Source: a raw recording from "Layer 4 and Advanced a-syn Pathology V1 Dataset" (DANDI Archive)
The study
Alpha-synuclein preformed fibrils, which seed Lewy-like aggregates, were injected into mouse primary visual cortex (V1), and neuronal calcium was imaged there in vivo months later. One part targets layer 4 (Scnn1a-Cre:GCaMP8s mice, 3-6 months after injection); another uses Thy1-jRGECO1a mice at an advanced stage.

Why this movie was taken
It is one of many raw recordings, here a spontaneous activity run in live mouse 1149, 5 months after injection. The file does not say whether this mouse got fibrils or was a control. Two-photon imaging shows GCaMP8s, mainly in layer 4 excitatory neurons; it brightens when they fire and does not label aggregates. Left: fluorescence, fixed contrast. Right: same field, rise above each pixel's 30th percentile in this clip, black 0% to white +138%; fine speckle is noise, and embossed edges are tissue motion. The clip is a 59.6 s excerpt (raw frames 1991-2590 of 3000, at 10 per second), 4 raw frames averaged into each of 150 frames, 0.4 s apart, so very brief events are blurred. Frames were rigidly aligned and smoothed. Scale is not recorded; the view may be rotated or mirrored.

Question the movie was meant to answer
Which neurons in this field change in calcium during a spontaneous run, when, and how are the changes distributed in space and time?

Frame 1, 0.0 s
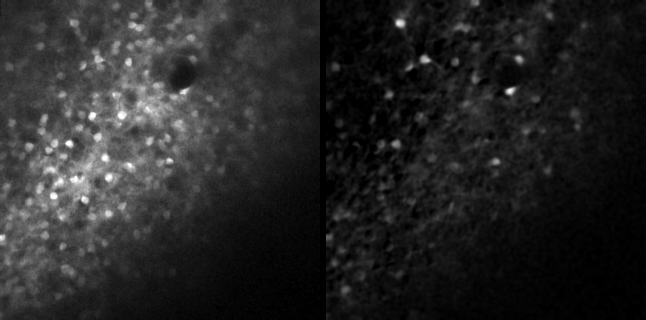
This is a living patch of mouse primary visual cortex, where mainly layer 4 excitatory neurons carry GCaMP8s. These cells receive visual thalamic input and excite one another and the upper layers. When one fires, calcium enters through voltage-gated channels, binds the sensor and brightens the soma; pumps and buffers then clear it. Between the somata, labelled dendrites and axons form the hazy neuropil. The round, unlabelled gap is probably a blood vessel cut across, and the labelled cells fade out on one side of the field, perhaps from weaker expression, the tissue's tilt or poor optical access. The run asks how this circuit behaves without a presented stimulus, five months into a study of alpha-synuclein seeding; neither aggregates nor this mouse's treatment can be read from the signal.

At this moment activity is sparse and scattered. Perhaps a dozen or two somata stand clearly above their own baseline, including two bordering the vessel and one farther away with a thin process, probably a dendrite, also raised. Many somata that are bright in raw fluorescence show little rise, so their brightness probably reflects expression or resting calcium more than current firing. The neuropil is only faintly elevated, arguing against a strong field-wide burst. Some of these signals may be decaying from spikes before the clip began.

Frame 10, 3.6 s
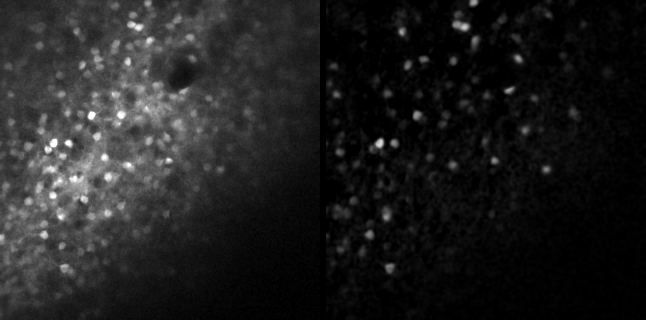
The active set turns over cell by cell, and one brief rise is shared by the whole tissue. The neuron with the raised process and another strongly active cell decline, although the tissue also shifts slightly in the first 0.8 s, and the brighter of the two beside the vessel has dimmed by 3.6 s, consistent with less firing and calcium being cleared. Others take over at different times. A close pair rises within about a second and stays high, another soma holds from 0.8 s, and one toward the dim side comes up by 2.4 s. At 3.2 s a soma far from the vessel and its thin process, probably a dendrite, brighten abruptly; by 3.6 s the process has faded while the soma remains raised, perhaps because thin branches clear calcium faster. One of two adjacent cells then jumps.

Just before this, at 2.8 s, neuropil rises 12-15% above its usual level in every part of the labelled tissue, and is back near that level by 3.6 s. The imaged structure stays the same, so brief shared input to axons and dendrites probably drives it. In mouse V1, GCaMP8s falls by half in a median of 0.14 s after a visual response [PMC10060165], so plateaus lasting seconds probably reflect repeated spiking.

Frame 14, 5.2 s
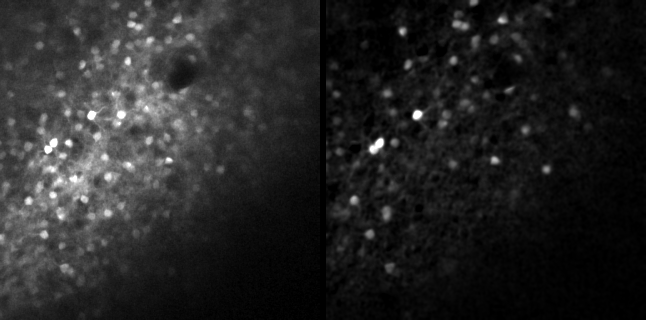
Activity now concentrates in a few strongly driven neurons while the rest of the field stays sparse. The cell that had just jumped in the adjacent pair climbs further by 4.0 s, and its touching partner follows over the next 0.4-0.8 s until both saturate the display. The staggered rise suggests separate spike trains, perhaps with shared input or recurrent excitation; signal spilling between touching somata may add to it, but cannot easily explain the partner's full rise.

A third soma nearby, already moderately active, brightens sharply between 4.0 and 4.4 s and stays high, and two thin diverging processes, probably dendrites, light up with it. Back-propagating spikes probably open calcium channels there, and their persistence to 5.2 s fits continued firing. A cell away from this group switches on by 4.4 s, while the soma that lit abruptly at 3.2 s and both vessel-side cells fade.

Neuropil rises, falls by 4.8 s and rises again by 5.2 s, together in all parts of the labelled tissue. The imaged structure does not change with it, so a focus shift is an unlikely cause; brief, repeated shared input is the better explanation.

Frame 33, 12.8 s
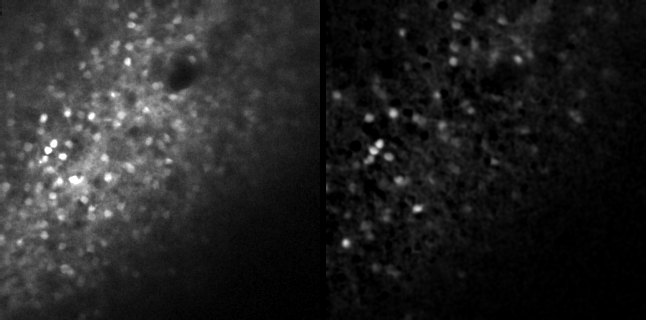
The strongly driven neurons wind down one after another while other cells take over, so the sparse activity is redistributed. The soma with the lit dendrites stays at the display's ceiling through 8.8 s, drops through 10.4 and 12.0 s and is near baseline by 12.8 s; its processes fade over the same period. The touching pair holds longer and dims clearly only at the end. Because GCaMP8s clears faster than this, the drawn-out decline probably reflects a tapering spike train, perhaps from weakening input or spike-rate adaptation.

Meanwhile, a soma near the pair switches on between 8.0 and 8.8 s, holds to about 11.2 s and has lost nearly half its signal by 12.8 s. A cell beside the pair climbs more gradually to 12.4 s and remains active. This local succession could involve shared or recurrent input, but timing alone cannot show a connection. From 12.4 s the pattern of quiet, steadily labelled structures also begins to change, and by 12.8 s soma-sized patches fall below baseline. The imaged depth is probably starting to shift, so the newest brightenings and the last drop of the pair and its neighbours cannot be read as activity alone.

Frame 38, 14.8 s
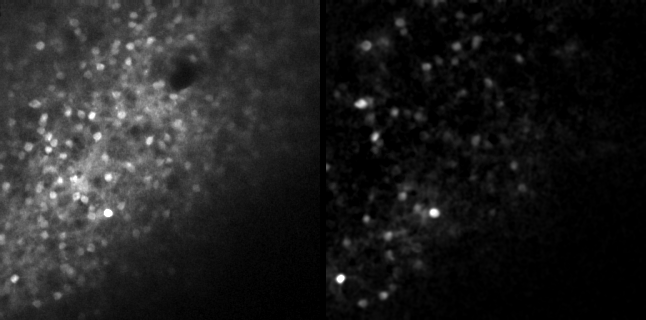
Different neurons come into view between 12.8 and 14 s, so most of this abrupt turnover probably comes from a change in imaged depth, not from a sudden switch in firing. Quiet, steadily labelled structures change over the same few frames as the active set. Several somata that now stand out, including one far from the dim side that saturates the display by 14.0-14.4 s and a ring-shaped one near the field's edge, had no distinct outline in raw fluorescence before. A resting labelled neuron would normally be faintly visible, so these cells have probably moved into the imaged plane.

The firmest calcium rise is in a soma toward the dim side. It was already outlined in raw fluorescence but barely raised at 12.8 s, then gains almost 100% by 13.6 s and stays very bright to 14.8 s. Its steep rise and sustained signal suggest a burst followed by continued spiking, although the depth change may exaggerate them. The touching pair and the cells around it fade, either from calcium clearance or because they are leaving the plane. Neuropil dips at the end and gives no sign of a sustained field-wide burst.

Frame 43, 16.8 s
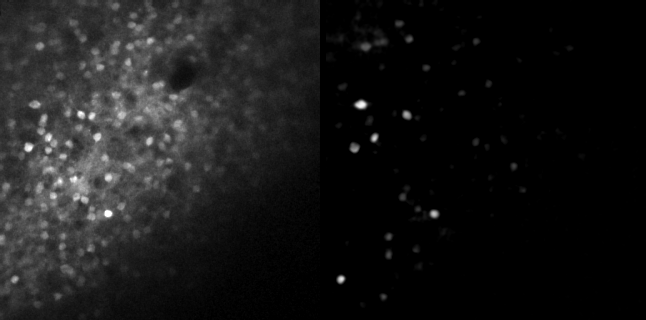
A few neurons stay strongly active while the imaged depth keeps moving, so persistence is easier to trust here than recruitment. The cell toward the dim side and two distant ones remain bright from 14.8 s to about 16 s, long enough that repeated spiking is more likely than one brief response. Two other somata, faint or barely raised at 15.2 s, climb by 15.6-16.0 s, and a neighbour brightens at about the same time with a faint process between them. Spiking could do this, but quiet structures also change at 15.6 and 16.4 s, so the cells may partly be entering the plane. One shows a bright crescent, as expected when the plane cuts cytoplasmic GCaMP8s beside a nucleus that largely excludes it; the process does not establish a synapse.

Neuropil lifts slightly around 16.0 s, then falls to 9-16% below its usual level by 16.8 s as several of the strongest somata dim too. Less shared input could quiet axons and dendrites, but the structure is changing at the same time, so this particular fall is weak evidence of network silencing.

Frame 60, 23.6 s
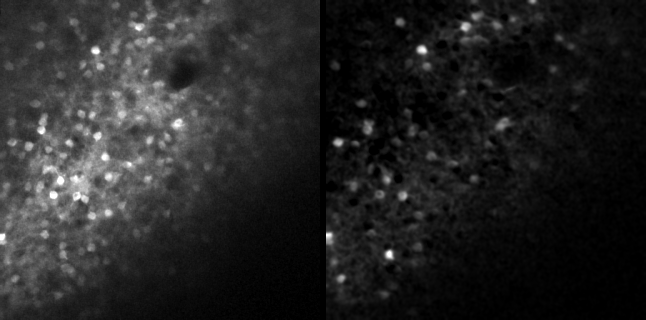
The circuit ends this interval with its clearest shared event so far, after a period in which the imaged depth probably exchanges some cells. The cell toward the dim side and one distant cell decline by about 19 s. Two others stay bright through 21.2 s, and a soma that appears by 17.6-18.0 s holds for about three seconds; all three weaken together by 22.4 s while a new soma saturates the display by 21.6 s. Motion at 21.2 s and changing quiet structures near 22.0 s mean that this handover may be partly a shift of plane. The new soma was visible in raw fluorescence beforehand and stays bright, so repeated spiking probably contributes.

Neuropil then rises toward the dim side by 22.4 s and across all the labelled tissue by 23.6 s, up about 17% in 0.8 s. Dozens of somata rise with it and none clearly falls, including one at the field's edge. The imaged structure barely changes, and the contrast of steady somata grows less than half as much as the field. A uniform brightness change would scale both equally. Input shared from thalamus or cortex, driving axons and dendrites while some cells spike, is the best explanation.

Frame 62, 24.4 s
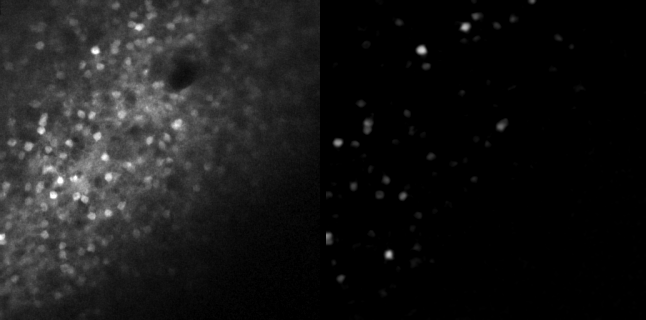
The shared event ends quickly, leaving the same neurons visible at lower brightness. The two strongest somata, a close pair and several weaker cells keep their positions and stay above baseline at 24.4 s, though most are dimmer. Their persistence fits continued spiking in the strongest cells and calcium clearance in the weaker ones.

The neuropil weakens slightly by 24.0 s, then drops below its usual level throughout the labelled tissue within one 0.4 s step; the field loses about 18% in 0.8 s. This is fast enough for calcium: in mouse V1, GCaMP8s falls by half in a median of 0.14 s after a visual response [PMC10060165]. The same structures remain in view and steady somata lose only about 7% of their contrast, so neither refocusing nor a common loss of light explains most of the fall. The neuropil calcium that rose at 23.6 s has probably been cleared as shared input ended. In other V1 recordings, neuropil fluctuations are likewise coherent over long distances [PMC5519560]. The frames cannot show whether the input came from thalamus or other cortical cells.

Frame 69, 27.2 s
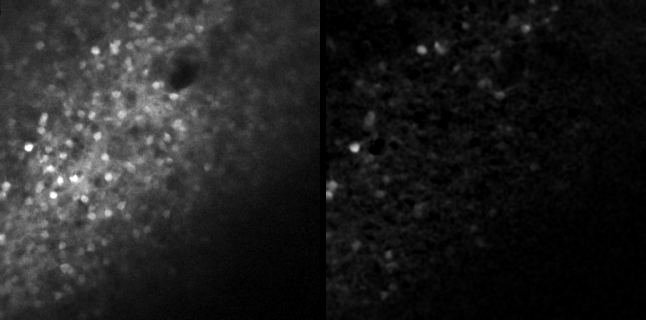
The circuit returns to turnover: the cells left from the broad episode fade and a few new neurons take over. The close pair, the strong soma farthest toward the dim side and many weaker ones decline from 24.4 to 26.4 s, faster than the strongest soma, which dims gradually and is still raised at 27.2 s, probably with slowing spikes.

As one soma fades, a neighbour switches on at 25.2 s, first as a rim, then nearly filled by 25.6 s, and stays very bright. The rim fits cytoplasmic GCaMP8s around a nucleus, and the sustained signal fits repeated spiking. A crescent-shaped soma beside the strongest cell is raised by 26.4 s, and a pair at the labelled tissue's edge strengthens by 27.2 s. A soma near the vessel brightens only then, with a thin process, probably a dendrite.

Neuropil lifts at 25.2 s, falls by 26.4 s and lifts again at 27.2 s in every part of the tissue. These lifts are too short for sustained drive but fit repeated brief shared input. Quiet structures drift slowly over this interval, and soma-sized patches beside the new bright cell fall below baseline, so a gradual depth change may contribute to which somata come and go.

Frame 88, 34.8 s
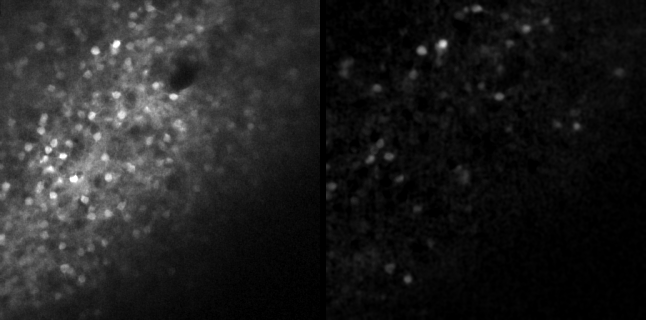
Activity passes between cells over these 7.6 s while a few neurons hold their signal, but a slow drift in imaged depth runs alongside. The soma that dominated at 27.2 s dims stepwise and is near baseline by 32.8-33.6 s, too slowly for calcium clearance after one brief response. Its spiking may taper, or it may be leaving the plane. The pair cut by the field's edge follows a little later.

Far from them, one soma stays raised throughout while two touching neighbours diverge: both are up by 29.6 s, then one brightens further as the other fades, which argues against a purely shared signal, though a changing cut through the two cells could contribute. The vessel-side soma outlasts its process, peaking near 31.2 s after the process has faded by 28.4 s.

Beside the declining soma, a small cluster comes up in changing combinations, in a place that was below baseline at 27.2 s, so refocusing may contribute here too. By 33.6 s a cell toward the dim side strengthens and persists. Neuropil lifts at 29.6 and 33.6 s without lasting, so any shared drive is brief.

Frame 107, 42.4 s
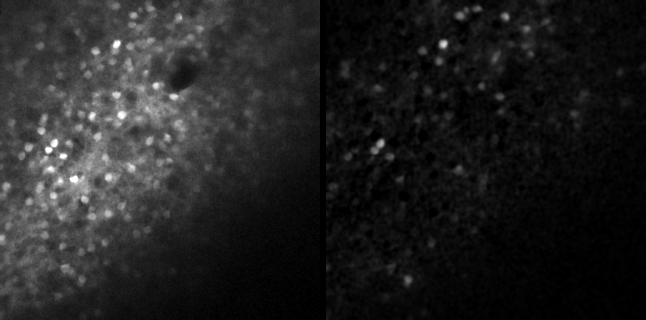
A small set of neurons keeps firing while partners around them trade activity, and the view is now steady enough to trust most of these changes. The brightest soma stays raised throughout, is lower from about 36.0 to 39.6 s and is strong again by 42.4 s, so its spiking probably continues at varying rates. In the cluster farthest from the dim side, two touching somata strengthen together by 37.2 s, then swap: one leads at 38.4-41.2 s, the other at 42.4 s. This argues against signal spill-over as the sole cause and suggests partly independent spike trains. Nearer the vessel, one cell is up at 37.2-38.4 s and its neighbour peaks at 40.0 s. The vessel-side soma fades by 37.2 s and partly recovers by 42.4 s.

A shared event opens the interval. Neuropil rises first around the vessel at 36.0 s, while the far side of the labelled tissue stays low, then across the tissue at 36.4 s. Several somata, including the touching pair, climb with it, and a soma near the brightest jumps by 36.8 s and dims over about four seconds. The tissue does not measurably move, so input that spreads or arrives unevenly is more likely than motion.

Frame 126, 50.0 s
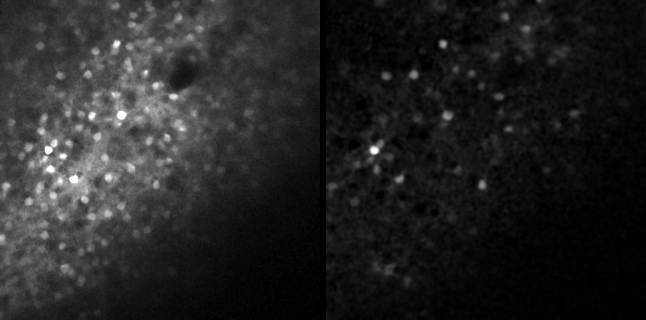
One neuron now fires far more strongly than its neighbours, starting during a brief rise shared by the tissue. In the touching pair farthest from the dim side, the previously weaker soma jumps between 43.6 and 44.8 s and stays near the display's ceiling to 50.0 s, while its partner dims but remains raised. Such a long plateau, with the same structures in view, probably needs repeated spiking; the partner's different course argues against spill-over alone.

Neuropil rises toward the dim side and around the vessel by 44.0 s and across the whole tissue at 44.4 s. Many somata climb with it and none clearly falls, so shared input probably reaches most cells, yet only one responds with a long plateau. Its own excitability or inputs must differ, but the frames cannot show how.

Toward the dim side, a soma faint at 46.4-47.6 s peaks at 48.4 s and is still raised at 50.0 s. A soma between it and the vessel is strongest at the end, while the long-active one dips at 44.8 s, then recovers. Two neighbouring somata stay raised from about 43.6 s, standing out most when neuropil is low. Neuropil dips again at 47.6 s; somata remain raised, so this is no network silencing.

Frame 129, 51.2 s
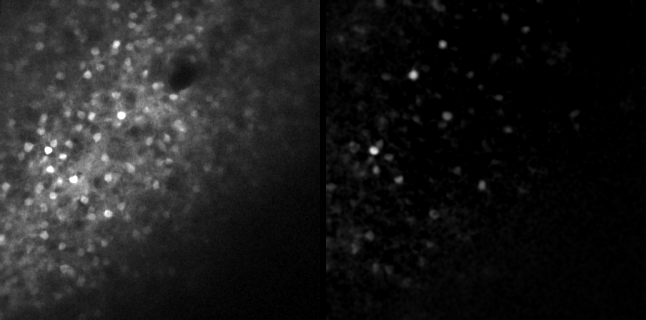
A mostly unchanged set of neurons keeps its activity through this interval, and the clearest new event is in one cell. Of two neighbouring somata similarly raised at 50.0 s, one brightens between 50.4 and 50.8 s and holds to 51.2 s as the other fades almost to baseline. Fresh spiking in the first while the second clears calcium would explain this, and their opposite courses argue against a field-wide brightness change as the sole cause.

The dominant soma of the touching pair stays near the display's ceiling to 50.8 s and is only slightly dimmer at 51.2 s, so its spiking probably continues. A cell close to it strengthens at 50.4 s but is dimmer again by 51.2 s, too brief a change to establish recruitment. The recently activated soma toward the dim side holds, then dims slightly.

Neuropil lifts at 50.8 s and falls by about 9% at 51.2 s, while the contrast of steady somata falls by less than half as much. That favours the end of a brief shared input over a common loss of light, and the surviving somatic signals show that the network is not silent.

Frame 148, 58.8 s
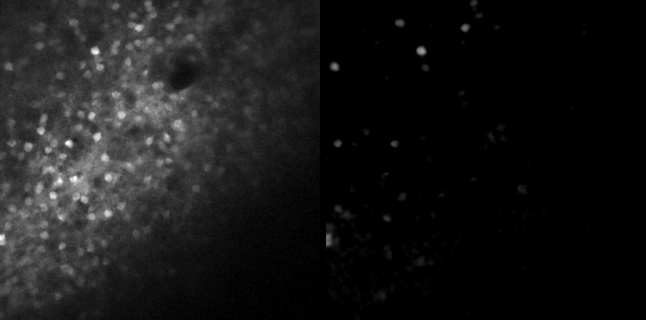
The visible active set changes in two steps, and both coincide with shifts in imaged depth, so the circuit need not have replaced its firing neurons. From 51.6 s the long-dominant soma fades, losing nearly half its signal by 52.4 s and reaching baseline by about 55.2 s; the bright cell nearer the vessel also fades by 53.6 s. Three somata on the side away from the dim region are up by 52.4 s and hold through 55.2 s, one as a crescent cut beside its nucleus. These three were also active, more or less strongly, at 17-21 s, when quiet structures looked partly similar. A sharper structural change at 55.6-56.0 s brings up another group within one or two frames, including cells bright at 21.6-24.4 s, while the earlier three decline.

Cells probably enter and leave the plane together, and their fading cannot be taken as spiking that stops. Within each depth, the signals that last seconds still fit repeated spiking. By 57.6 s, with the view steadier, several somata away from the dim side rise together, as expected from shared input, and dim by 58.8 s. The neuropil lift at 52.4 s is brief and comes during the first shift, so it is harder to interpret.

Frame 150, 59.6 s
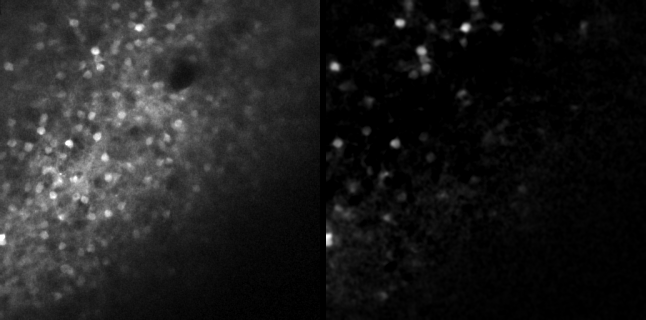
The clip ends as many of the active neurons brighten together. The strongest soma at 58.8 s weakens slightly at 59.2 s, while another soma climbs; by 59.6 s both are brighter than at 58.8 s. A soma nearer the centre of the labelled tissue becomes visible by 59.2 s and stays weakly raised, while one cut by the field's edge roughly doubles its signal at 59.6 s, consistent with fresh spiking.

Neuropil lifts within that last step in most parts of the tissue, and about twenty somata rise with it while none clearly falls. Several of them, including the edge cell, also rose together at 23.6-24.0 s and again around 57.6 s. The imaged structure is steady from 58.8 to 59.6 s and soma contrast grows much less than the field, so shared input is more likely than refocusing or a change in brightness. With no frames after it, its duration is unknown.

Across the minute, sparse somatic plateaus run alongside brief rises shared by the tissue. Which somata appear also depends on the imaged depth, so turnover seen during a depth change is weaker evidence than events at a steady depth.

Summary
This patch of V1 stays active without a presented stimulus. Layer 4 excitatory neurons brighten in small sets as calcium binds GCaMP8s and dim as it is cleared, while neuropil lifts briefly across the tissue again and again. By 5.2 s a touching pair and a neighbour with lit processes, probably dendrites, dominate; the neighbour is near baseline by 12.8 s. Broad lifts with many somata peak at 2.8, 23.6, 36.4, 44.4 and 59.6 s. At 44.4 s one soma of the pair begins a plateau near the display's ceiling that lasts to about 51 s. Plateaus lasting seconds outlive GCaMP8s decay, so they probably reflect repeated spiking. Much of the abrupt turnover, at 12.8-14, 15.6-18, 21-22, 51.6-53 and 55.6-56 s, accompanies changes in quiet structures, so neurons probably enter and leave the imaged plane then.

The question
The movie answers this partly. It shows which somata change at a steady depth: the touching pair and its neighbour from 3.6 s, the same pair trading dominance at 37.2-44 s, and single cells at 44.4 and 48.4 s. Strong plateaus are sparse and staggered. Brief shared rises also occur: neuropil often lifts throughout the labelled tissue and falls within about a second, sometimes starting in one region. A simple brightness change is unlikely to cause most of this, because steady somata gain contrast only about a third as fast as the field, and the structure in view does not change with each lift. Where depth shifts, apparent onsets and endings cannot be separated from cells moving into or out of the plane. Spike counts, connections, quiet cells in the dim region and any effect of alpha-synuclein cannot be determined.

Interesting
1. Several separated somata, including the field-edge cell, rise together with neuropil at 23.6-24.0 s and again at 57.6 and 59.6 s. The depths are partly alike, so refocusing helps to bring the cells back into view, but the joint rises occur while depth is steady. Confidence is high in the recurrence, moderate in shared input and low in a fixed ensemble. Test whether they co-activate above chance across the full run, with a structural marker or multi-plane imaging to track depth.

2. Touching neurons rise together, then trade dominance (37.2-44 s), and one alone holds a plateau after the shared rise at 44.4 s. This could reflect separate inputs, local inhibition or different excitability. Confidence is moderate to high that their spiking differs, because depth is steady, and low on mechanism. Test with neuropil-corrected full-rate traces, then paired recordings or single-cell optogenetic stimulation.

3. The active set seen at 17-21 s partly returns at 52.4-55.2 s, when quiet structures look partly similar again; across the clip, similar structure goes with similar active cells. Depth therefore probably selects much of what appears to be network turnover, including the ending of the long plateau after 51.6 s. Confidence is high in the association, moderate that depth is the main cause. Test with a second, activity-independent colour and depth correction, before comparing plateau durations in fibril-injected and control mice.

